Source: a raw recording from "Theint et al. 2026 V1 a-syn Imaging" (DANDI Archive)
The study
Thy1-jRGECO1a mice received alpha-synuclein pre-formed fibrils, which seed aggregates, or a control solution in primary visual cortex (V1), and were imaged awake through a cranial window over the following months, as a model of Lewy body dementia.

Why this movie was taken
It is one of many recordings collected to compare spontaneous and visually evoked activity. Mouse 271, awake and head-fixed, 8 months after injection; the file does not say which injection it got. Upper layers of V1, depth not given. Left: fluorescence of the red calcium indicator jRGECO1a, brighter when neurons and their processes fire; it does not report aggregates. Right: same field, dF/F against each pixel's 30th percentile in the clip, black 0% to white +61%; faint flickering grain is photon noise. By protocol, gratings drifted in one of 8 directions for 1 s, with 3 s of gray between; onsets and directions are not in the file. Excerpt: raw frames 570-1169 of 1500 at 10 Hz, 4 averaged per frame (0.4 s), 150 frames, 0-59.6 s; pixels 1.1 µm. Frames were rigidly aligned; motion in depth remains, and bleaching is uncorrected.

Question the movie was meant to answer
Which neurons or processes, if any, change in fluorescence while gratings are shown, when, where and how strongly?

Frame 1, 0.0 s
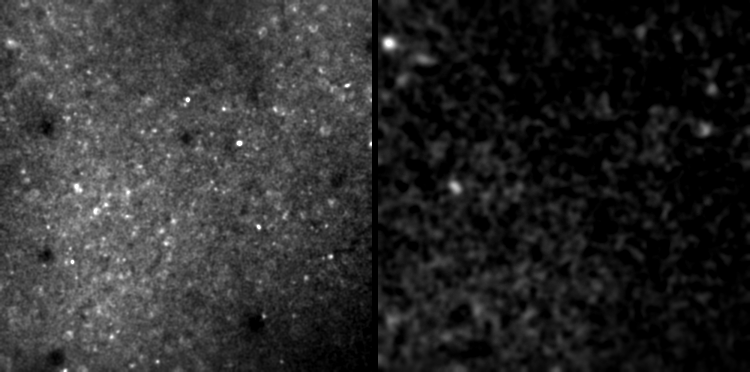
This is a patch of upper-layer visual cortex in an awake mouse, where Thy1-driven jRGECO1a fills a subset of excitatory, mostly pyramidal, neurons. Their dendrites, axons and boutons form the grainy neuropil. A few faint rings toward the upper right are probably cell bodies whose nuclei exclude the indicator, and the round dark gaps are probably vessels in cross-section or unlabelled cells. Small, steadily bright puncta could be processes cut end-on, or indicator accumulated in lysosomes, as reported for Thy1-jRGECO1a lines [PMC6181368]; brightness alone does not mean firing, nor does it mark synuclein aggregates.

When a neuron spikes, voltage-gated channels admit calcium, jRGECO1a binds it and brightens, then dims fast: in anesthetized Thy1-jRGECO1a mice the signal halves in about 0.11-0.18 s [PMC6181368], so a brief burst can be mostly gone one frame later. In mouse V1, many neurons prefer particular grating directions, so drifting gratings should recruit different sparse subsets, on top of spontaneous and arousal-linked firing.

At this moment activity is sparse. One compact structure near the upper-left edge is strongly above baseline, with a weaker elongated neighbour, another lies in the left-central neuropil, and fainter ones sit near the right edge. The lower-left neuropil is only slightly raised, close to noise. Without stimulus times, these elevations could be evoked, spontaneous or residual from earlier spikes.

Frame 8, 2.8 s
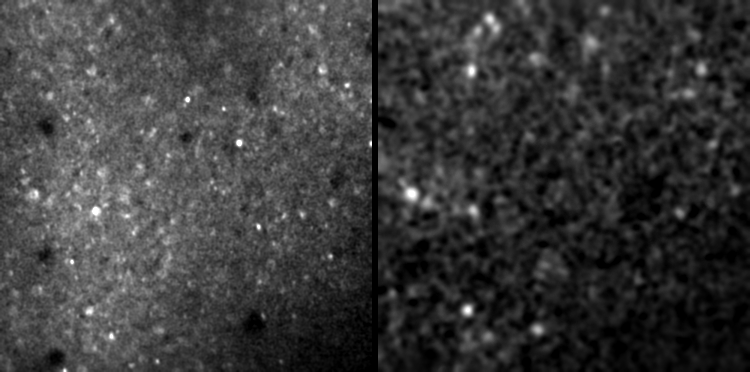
Activity in this patch falls quiet, then returns as a staggered series of brief calcium rises, first in single structures and then in the neuropil. The structures active at the start lose most of their signal by 0.4 s, as spike-driven calcium is pumped out and jRGECO1a releases it. The surrounding neuropil dims too, so input to the patch probably dropped, although movement in depth could contribute to such a field-wide change.

At 1.2 s, over still-dark neuropil, two lower-left structures reach the top of the dF/F scale and one left-central structure comes close, with a weaker one above centre. Only at 1.6 s is the neuropil modestly raised, most clearly right of centre, and most of those sites have already faded. A different left-central structure then brightens by 2.0 s, peaks at 2.4 s and is fading at 2.8 s. Others in the upper and lower left strengthen from 2.4 to 2.8 s, while one near the left edge appears only at 2.8 s. They are probably small somata or processes of different neurons.

Their turnover argues against one fully synchronous volley. A grating could recruit cells with different latencies, but so could spontaneous or arousal-linked firing; this interval cannot separate them.

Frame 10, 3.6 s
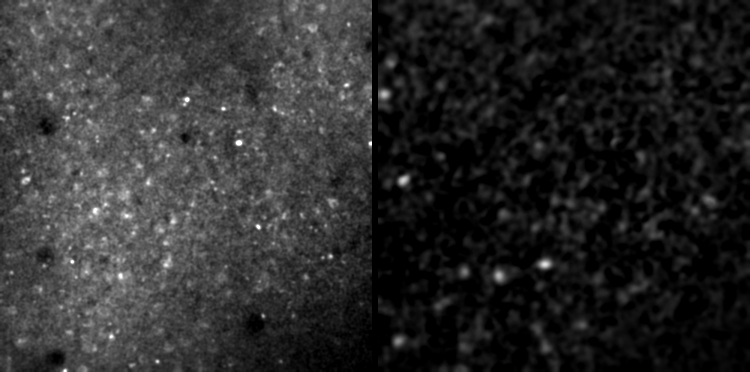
Activity passes to yet another set of small structures, and then the patch as a whole quiets. By 3.2 s the compact sites in the upper and lower left have lost most of their signal, while others brighten at the left edge, below centre and right of centre, the first two reaching the top of the scale. The right-hand site has a loose row of weaker spots beside it, perhaps one beaded process. The left-edge and below-centre sites persist, dimmer, at 3.6 s. A weak site at the left strengthens next to the one active at 2.8 s, and another appears in the lower-left neuropil.

The neuropil meanwhile drops by about 8% across the field from its 3.2 s crest, suggesting less shared input, although a shift in depth could add to this. Sites that vanish within 0.4 s need no such shift, because the indicator in these mice halves in well under that time. The active spots are about 7-9 µm wide, somewhat larger than the fixed bright puncta (about 5-7 µm) and nearly as large as the ring-like somata, so small or tangentially cut somata fit better than single boutons. Nothing here identifies a grating response.

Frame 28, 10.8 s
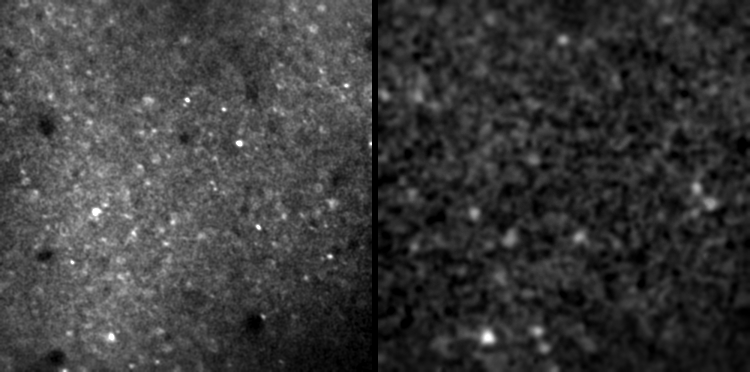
The patch swings between quiet and more active states, culminating in one of its strongest local calcium rises so far. The neuropil is dim at 4.8 s, rises through the centre at 6.0 s while two sites on the right brighten, and dims again at 7.2 s, leaving one elongated left-central structure. At 7.6-8.0 s a structure there, already active at 2.4 s, returns to the top of the dF/F scale over dark neuropil. It sits on a bright punctum, so the absolute gain is modest, about a quarter above its own baseline. By 9.6 s a compact structure left of centre also reaches the top, another flares at the upper-left edge, and at 10.0 s the first persists while several upper-left neighbours join. Most have faded by 10.8 s, as a lower-left site strengthens.

The central flare, roughly doubling local fluorescence, is probably a burst of spikes in one neuron: surrounding landmarks hold steady at 9.6 s, so a depth shift explains it poorly. It is roughly 9-11 µm across, as expected of a small soma.

The even neuropil rise at 10.8 s is less secure. One dark gap has blurred and a dark streak near the upper right has sharpened, suggesting tissue movement in depth. Grating-driven and spontaneous firing remain inseparable.

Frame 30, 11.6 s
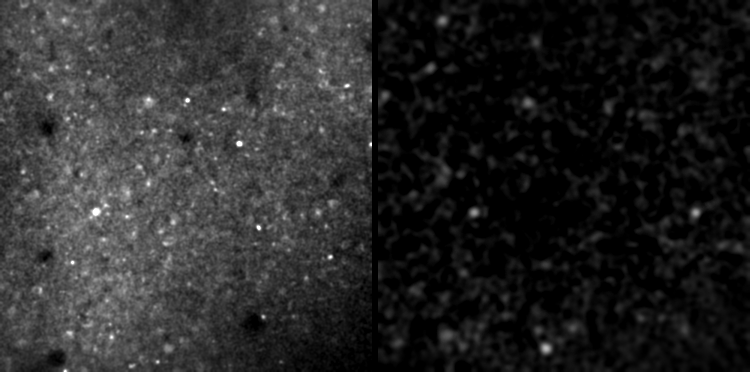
A short burst of scattered activity crests at 11.2 s, then the patch goes quiet. By 11.2 s the strong lower-left site has nearly gone, while at least five others brighten: two near the upper-left edge, one beside a ring-like probable soma above centre, one at the right and one near the lower margin. At the right, one member of the active pair fades as a new site just below flares, so neighbouring structures again fire out of step. So many strong sites together could reflect a shared drive such as a grating or arousal, but without onsets neither can be assigned.

By 11.6 s the neuropil has dropped sharply. The lower-margin and right-hand sites still hold more than half their signal, longer than indicator kinetics alone would give, so their neurons probably kept firing as the shared drive ended; the upper-left pair has largely faded. A dark gap and fine puncta sharpen at the same time, so returning focus probably contributes to the neuropil drop. The left-central elevation coincides with a bright punctum, but that site dimmed and flared at 2.4 and 8.0 s, so it may be a firing structure rather than a fixed one.

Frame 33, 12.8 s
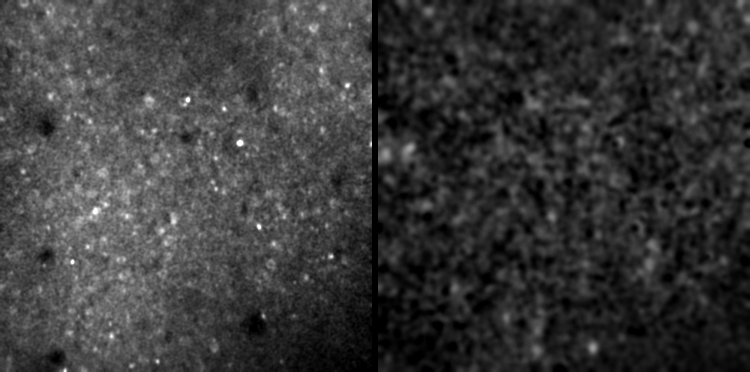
The patch falls to one of its quietest states so far, then its fluorescence rises almost everywhere within one 0.4 s step. Neuropil dims further through 12.4 s, leaving a few compact sites: a new one right of centre, one in the lower left, and the right-hand site, which faded at 12.0 s and re-brightened, perhaps from a second bout of spikes. By 12.8 s mean fluorescence has jumped by about 12% and these have merged into a raised background, while two sites at the left edge and a few near the lower margin stand out modestly.

A broad rise could mean shared input, from a grating or arousal, reaching many axons and dendrites at once. Tissue movement may contribute: one dark gap blurs and faint ring-like probable somata become clearer. But the fixed bright puncta keep their brightness on average and sideways shifts stay under half a micrometre, so movement is unlikely to supply most of it. No grating response can be assigned.

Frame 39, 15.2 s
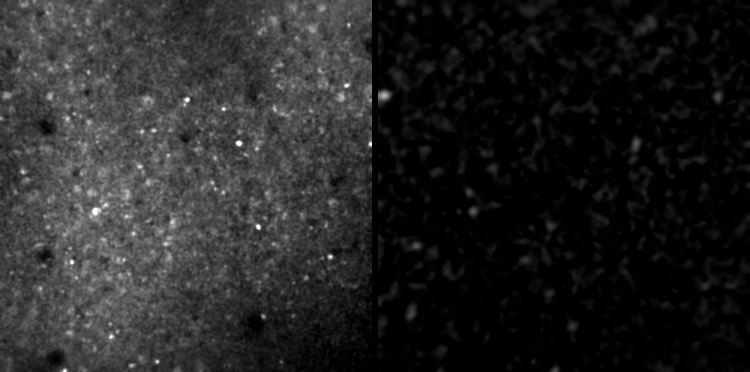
Neurons in this patch fire one of the most widespread bursts so far, passed between different cells for about 1.6 s before the patch goes quiet. At 13.2 s a left-edge site reaches the top of the scale while others flare along the upper left and right, over raised neuropil. By 13.6 s many are fading as new sites rise, including a left-edge structure that stays at the top of the scale through 14.0 s and the ring-like probable soma above centre, which stays raised as long. A lower-left site and one right of centre then peak at 14.4 s, and both persist to 14.8 s. Such persistence beside steady landmarks supports continued spiking, because indicator decay alone would have removed most of the signal.

At 14.8 s a thin, oblique process lights along its length toward the upper right, probably a dendrite or axon carrying calcium, though a depth shift could have brought it into focus. By 15.2 s nearly everything has dimmed; jRGECO1a is quick enough for this if spiking simply stops, so movement need not be invoked.

The 13.2 s burst suggests that the 12.8 s rise was at least partly neural. A grating or arousal could recruit cells this way; neither can be assigned.

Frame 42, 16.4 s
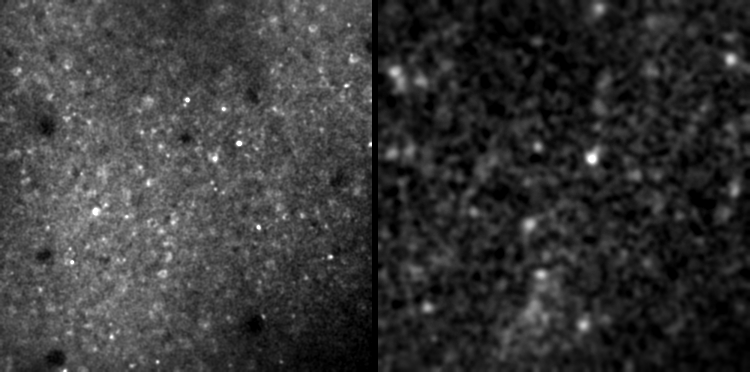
The patch falls as quiet as in its earlier lulls at 15.6 s, then neurons fire together again. Neuropil rises faintly at 16.0 s, with one site toward the upper right and the first sign of another below centre; by 16.4 s the background is raised everywhere and about ten compact sites stand out. The strongest, just right of centre, reaches the top of the scale within 0.4 s while the bright punctum beside it stays steady, so a burst of spikes is likely.

The site below centre coincides with a ring-like probable soma, and a diffuse, oblique patch of neuropil brightens beneath it. That patch could be dendrites and axons sharing input, though not necessarily that cell's own.

Fixed puncta change little on average, so a depth shift probably adds little to the background rise. The broad rises so far tend to come as two crests 1.2-1.6 s apart (1.6 and 3.2 s, 9.6 and 10.8 s, 13.2 and 14.8 s), with similar spacing at multiples of about 4 s, the grating cycle. The 11.2 s burst belongs to such a second crest; the 16.4 s rise comes earlier than the pattern predicts. A grating-linked part is plausible, but a few cycles do not prove it.

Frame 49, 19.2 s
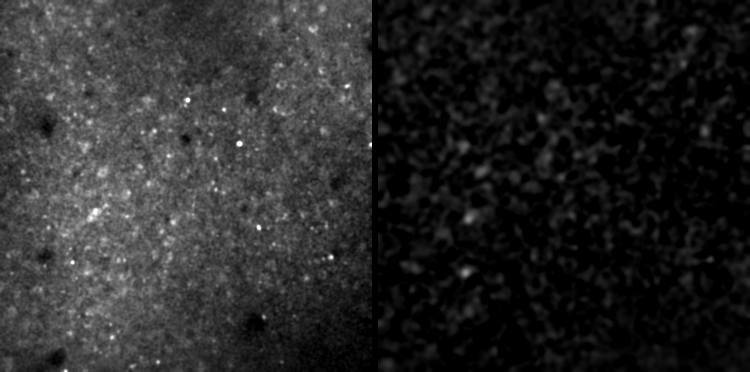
The 16.4 s burst passes between cells, recurs briefly, then the patch goes quiet. By 16.8 s the oblique neuropil patch has gone, and the strong site just right of centre dims as another, left of centre and above, reaches the top of the scale. That second site still holds about half its signal at 17.2 s, longer than indicator decay alone would leave, so its neuron probably kept firing at a lower rate.

At 17.6 s the right-of-centre site flares again beside a steady punctum, so the same structure probably fired two spike bursts about 1.2 s apart. Sites below centre, in the lower left and at the right edge join in over raised neuropil, suggesting shared input. A site at the right, modest at 17.6 s, is stronger at 18.4 s despite dim neuropil, then fades, so its firing probably outlasted the general drive.

By 19.2 s little activity remains. The left-central bright site has dimmed and lengthened while ring-like probable somata sharpen, so its residual signal is probably movement in depth. The 17.6 s rise comes 4.4 s after the 13.2 s crest and 8 s after that at 9.6 s, which suits a grating-paced rhythm better than the 16.4 s rise did, although spontaneous firing may be layered on top.

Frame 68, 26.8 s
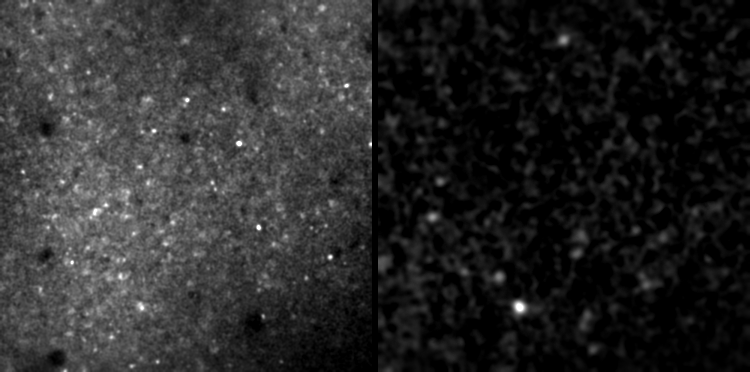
The patch moves from one broad rise to sparse firing, dominated by a strong left-central burst at 24.8-25.2 s. At 20.0 s the bright left-central site flares, followed at 20.4 s by one in the lower left; by 21.6 s neuropil is raised across the field and sites along the upper-left edge are strong. Shared input could do this, but blurred dark gaps and a dark-bright pair near that edge suggest movement adds to it.

From 23.2 s the neuropil is mostly dim, so the compact sites stand out as local activity. One at the right, the same place as at 11.2 s, climbs from 23.2 s to roughly twice its resting fluorescence at 23.6 s, fades, and flares again at 25.6 s, so its neuron probably fired repeatedly. A left-central structure, large enough for a soma, stays at the top of the scale through 24.8-25.2 s and fades by 26.0 s, with a nearby lower-left site strong only at 24.8 s.

By 26.8 s these have dimmed and a new lower-left site reaches the top of the scale beside steady landmarks, probably a spike burst. The upper-right rings have faded since 19.2 s, so depth has shifted somewhat. No single site's timing can yet be tied to a grating.

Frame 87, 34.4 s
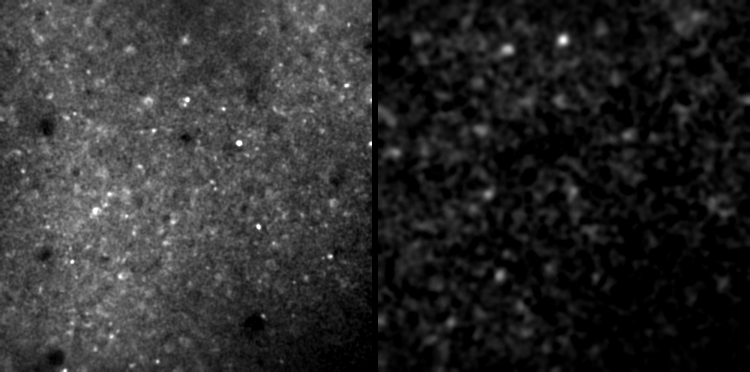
Neurons in this patch go from near silence at 28.0 s to a spatially clustered burst at 28.8-29.2 s. One structure right of centre leads at 28.8 s, and by 29.2 s three closely spaced ones, two of them touching, flare while the bright punctum beside them stays steady, so calcium entry from spiking explains them better than a depth shift. Neuropil around them is raised in an oblique band, and more sites join near the lower margin and toward the upper right, suggesting input shared by a local group of axons and dendrites.

That group is fading at 29.6 s and dark by 30.4 s, while a structure just above centre fires from 29.6 to 30.4 s and one at the left edge joins it at the end. At 31.6 s a broad neuropil rise brings many scattered sites, the strongest near the upper-left edge; fixed puncta dim by several percent then, so movement may add to it. A right-hand site is raised at both 30.4 and 32.0 s.

Near the upper margin, one site brightens from 32.8 s, more than doubles its fluorescence at 33.6 s and stays strong to 34.4 s; it was also weakly active at 26.8 s. Such a plateau means sustained firing, since the indicator would otherwise dim within a frame or two. Its neighbour, raised at 28.0 and 30.4 s, returns at 34.4 s. These structures probably fire repeatedly, whether grating-driven or spontaneously.

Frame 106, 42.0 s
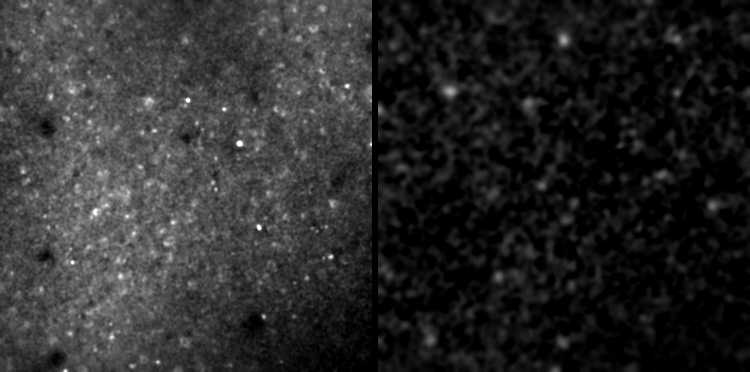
Neurons in this patch fall almost silent at 35.6 s, rise together at 36.4 s, then fire sparsely, one small set after another. At 36.4 s neuropil brightens mainly through the left and centre while the upper-margin site and a close neighbour flare side by side. A lower-margin site is strong at 36.8 s. The upper-margin site returns at 37.6-38.4 s; one at the right and one in the lower left are strongest at 38.4 s and fade over the next 0.8-1.2 s, when a different right-hand site, the one that flared at 11.2 and 23.6 s, and one at the upper left are active. A separate structure close beside that lower-left site is raised more weakly at 39.6 and 42.0 s.

Between 40.4 and 40.8 s a left-edge structure climbs to the top of the scale beside steady landmarks, doubling its fluorescence, probably a spike burst. Nearby neuropil rises while the right half stays dark, suggesting local input, although uneven tissue movement is possible. By 42.0 s it has dimmed to background.

The upper-margin site, active at 33.6-34.4, 38.0 and again at 42.0 s, recurs near the 4 s grating cycle, yet its flare at 36.4 s does not fit. The right-hand site's peaks at 11.2, 23.6 and 39.6 s are spaced by about 12 and 16 s, close to whole cycles. Grating-linked firing is thus likelier than before, though no single flare can be assigned.

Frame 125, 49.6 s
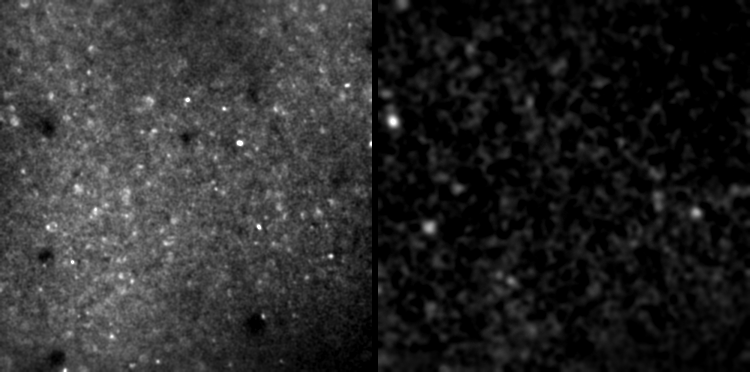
Neurons in this patch swing between broad rises and near silence in step with a roughly 4 s cycle. At 42.8 s the neuropil rises across the field while the upper-margin site and several at the left and lower left flare. It is dark at 44.4 s, when a lower right-of-centre site is already weakly raised; the neuropil is up at 45.2 s, and by 45.6 s that site is close to the top of the scale, so its calcium began rising before the wider recruitment. A left-central site is equally strong beside steady landmarks, probably a spike burst. Fixed puncta hold their brightness through this rise, so shared input probably explains most of it.

The neuropil crests again at 46.4 s and falls to its lowest level so far at 48.4 s, exactly 4 s after the previous trough. It rises again at 49.2 s, though fixed puncta dim by about a tenth then, so focus probably also shifts. At 49.2-49.6 s a different set fires: one site at the left edge, one on a small ring-like probable soma in the lower left, and one at the right.

That right-hand site was also active at 23.6, 27.6, 39.6 and 43.6 s, spaced by whole 4 s cycles, and weakly at 47.2 s. Its return 2.4 s later breaks the pattern, but over many cycles its timing is far from random, so part of its firing is probably grating-linked.

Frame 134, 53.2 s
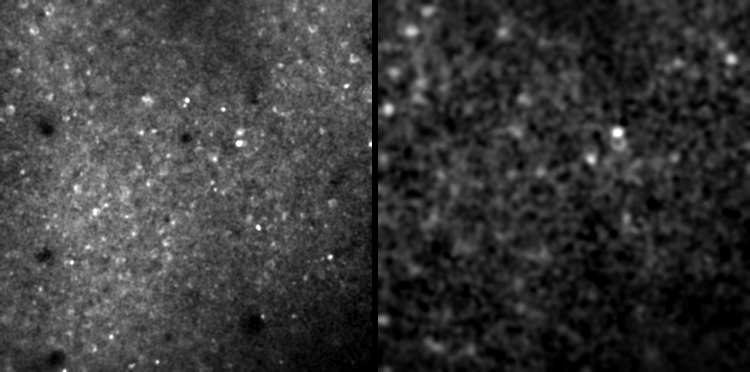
Neurons in this patch go through two broad bouts of activity separated by the clip's deepest lulls so far. By 50.4 s most sites active at 49.6 s have faded. The neuropil rises while new sites brighten, including the ring-like probable soma above centre, which stays raised at 50.8 s as lower-left structures flare. A right-hand site is strong at 50.8 s, dips at 51.2 s, then flares harder at 51.6 s, doubling its fluorescence over already fading neuropil, before falling at 52.0 s. That looks like two or more spike bursts in one structure rather than a single decaying transient.

At 52.0 s two structures in the upper left and upper right are strong over dark neuropil, so local spiking does not need a field-wide rise. They collapse by 52.4 s, when the patch is as silent as at 48.4 s. By 53.2 s the background rises again and a structure just above the steady bright punctum, right of centre, reaches the top of the scale. A second site, lower and to the left of the punctum, flares with it; this second one lies where the 16.4 and 17.6 s bursts occurred, so that structure is probably firing again. Fixed puncta dim a little, so movement may add slightly to the rise.

The troughs at 44.4, 48.4 and 52.4 s are 4 s apart, and the crests near 50.4-50.8 and 53.2 s match the two crests seen in earlier cycles. This supports a grating-paced part of the neuropil signal, although nothing marks which crest follows an onset.

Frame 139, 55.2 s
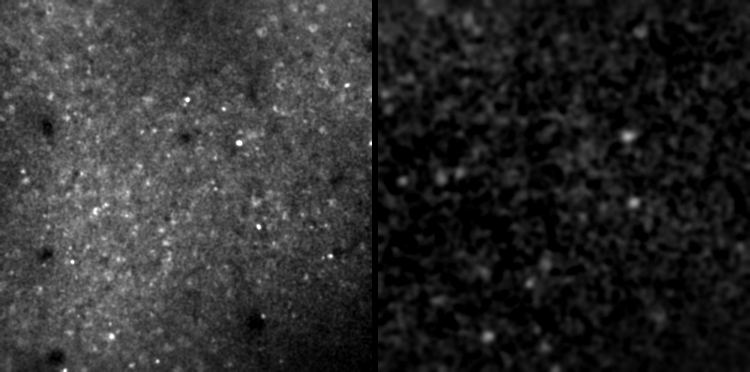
Neurons in this patch pass from the 53.2 s bout into staggered firing, and the field brightens once more at 54.8 s before it begins to fall at 55.2 s. A left-edge structure stays strong at 53.6 s and fades through 54.4 s; one near the lower margin appears at 53.6 s, holds at 54.0 s and then declines. Both lose signal over most of a second, several times more slowly than this indicator decays, so their neurons probably kept spiking at falling rates. The structure just above the right-of-centre punctum drops to about a third within 0.4 s, as expected if one short burst ended.

At 54.0 s central neuropil brightens in a patch, perhaps shared input to local dendrites and axons, and dims by 54.4 s. A site just right of centre outlasts it, while another, up and right of the punctum, flares beside steady landmarks, probably a spike burst. It lies about 13 µm from the 53.2 s structure, so it is probably a neighbouring cell or process rather than the same one.

The lower-left site at 55.2 s sits on a bright punctum that also flared at 10.8 s, so it may be an active structure as well as one sensitive to focus. The 54.8 s rise follows the 53.2 s one by 1.6 s, the same spacing as earlier double crests.

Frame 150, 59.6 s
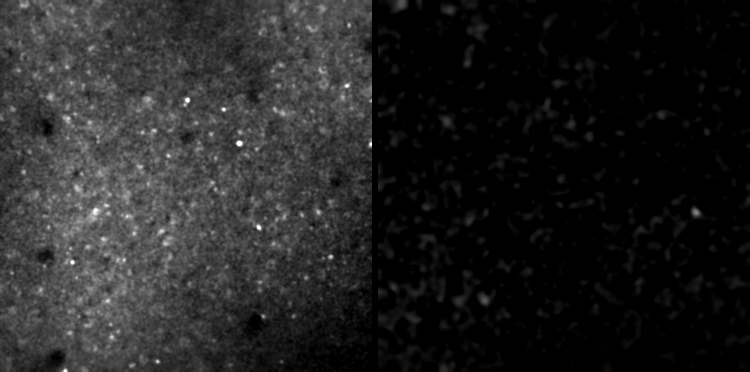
Neurons in this patch go silent, pass activity between small groups for about a second, and end nearly silent again. At 56.0 s only the left-edge structure is strong, and at 56.4 s almost nothing is, 4 s after the trough at 52.4 s. At 56.8 s a pair above and left of centre and a short row right of centre brighten over raised neuropil, suggesting modest shared input. Upper-left structures are strongest at 57.2 s, and at 57.6 s two lower-margin ones peak; one sits on a small, probable soma. Weak signals remain there at 58.0 s despite dark neuropil, as expected when calcium clears and jRGECO1a unbinds it.

Neuropil rises again at 58.8 s with one strong lower-left site, but by 59.6 s only a small right-hand structure stands out, the one that fired at 11.2, 23.6, 39.6 and 43.6 s. Fixed puncta stay about as bright as before, so the final drop is probably mostly lower activity.

The clip ends having shown sparse, changing, sometimes grouped firing on a field-wide 4 s rhythm. Across 15 cycles mean fluorescence swings by about 6-7% between trough and crests at the grating period, far more regularly than chance, so a grating-linked component is present. Without onsets, neither its latency nor the grating direction behind any flare can be read.

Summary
Excitatory neurons in upper-layer V1 admit calcium when they spike. jRGECO1a reports this in cell bodies and in neuropil, the mesh of dendrites, axons and boutons. Over one minute this patch alternated between near silence (deepest at 48.4 and 52.4 s) and firing by small, changing sets of structures, many about 7-11 µm wide and probably small somata. Broader bouts came near 3.2, 10.8-11.2, 13.2, 16.4-17.6, 29.2, 31.6, 36.4, 42.8, 45.2, 50.4-50.8 and 53.2 s, when several compact sites brightened, often over raised neuropil. Beneath this irregular firing, mean fluorescence rose and fell every 4 s, the grating period, with one trough and two crests about 1.6 s apart, a swing of about 6-7%. The clearest spike bursts were local flares beside steady landmarks (9.6, 16.4, 24.8-25.2, 29.2, 40.8 s). Most flares lost more than half their signal in 0.4 s, which this fast indicator allows (half-decay 0.11-0.18 s under anesthesia [PMC6181368]); those lasting longer probably reflect continued spiking. Movement in depth may have added to some field-wide rises, but fixed bright puncta mostly held steady and, with few exceptions, did not follow the 4 s rhythm.

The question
The movie answers this in part. Two things change. Scattered compact structures brighten briefly, the strongest by about 100-130% of resting fluorescence. Neuropil rises are weaker and spread over the whole field. Part of both is linked to the gratings: the field mean has its strongest rhythm at 4 s and repeats in both halves of the clip, and about a fifth of the strongest sites are timed to that cycle beyond chance (p < 0.01). In two black-screen recordings of the same mouse the field shows no such rhythm and at most 2% of sites do. Examples are a right-hand structure (23.6, 27.6, 39.6, 43.6 s) and a lower-margin one (25.6, 29.2, 45.6, 53.6 s). Neuropil responses to gratings are known to be strong and reliable in V1 [PMC5519560]. The link could be visual drive, or arousal and movement that the gratings provoke; dark gaps fill in slightly at the second crest, so movement may contribute there. Many flares fall outside the rhythm and are probably spontaneous. Onset latency, which crest follows a grating, direction preference and any effect of synuclein fibrils cannot be judged.

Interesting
1. The neuropil crests twice per cycle. This could be responses to grating onset and offset, or a visual response plus a later arousal or movement signal. I am fairly sure of the two crests, unsure of the cause. Stimulus times, gratings of different lengths, and pupil and running records would separate these.

2. One right-hand structure fires at the same place at least seven times, several of them whole 4 s cycles apart, yet skips most cycles. It could be a direction-selective neuron answering only its preferred gratings, or an excitable cell only loosely paced by them. Timing to the cycle is likely; selectivity is a guess. Longer recordings aligned to grating direction would test it.

3. Several puncta stay bright throughout, whereas the left-central one varies, flaring at 2.4, 8.0, 14.8 and 20.0 s by only about a quarter over a high baseline. The steady ones could be lysosomal indicator or autofluorescent lipofuscin; the variable one could be a firing structure holding such a deposit, or one moving through focus. I am unsure. Emission spectra, z-stacks and lysosomal staining, compared between control and fibril-injected mice, would help.

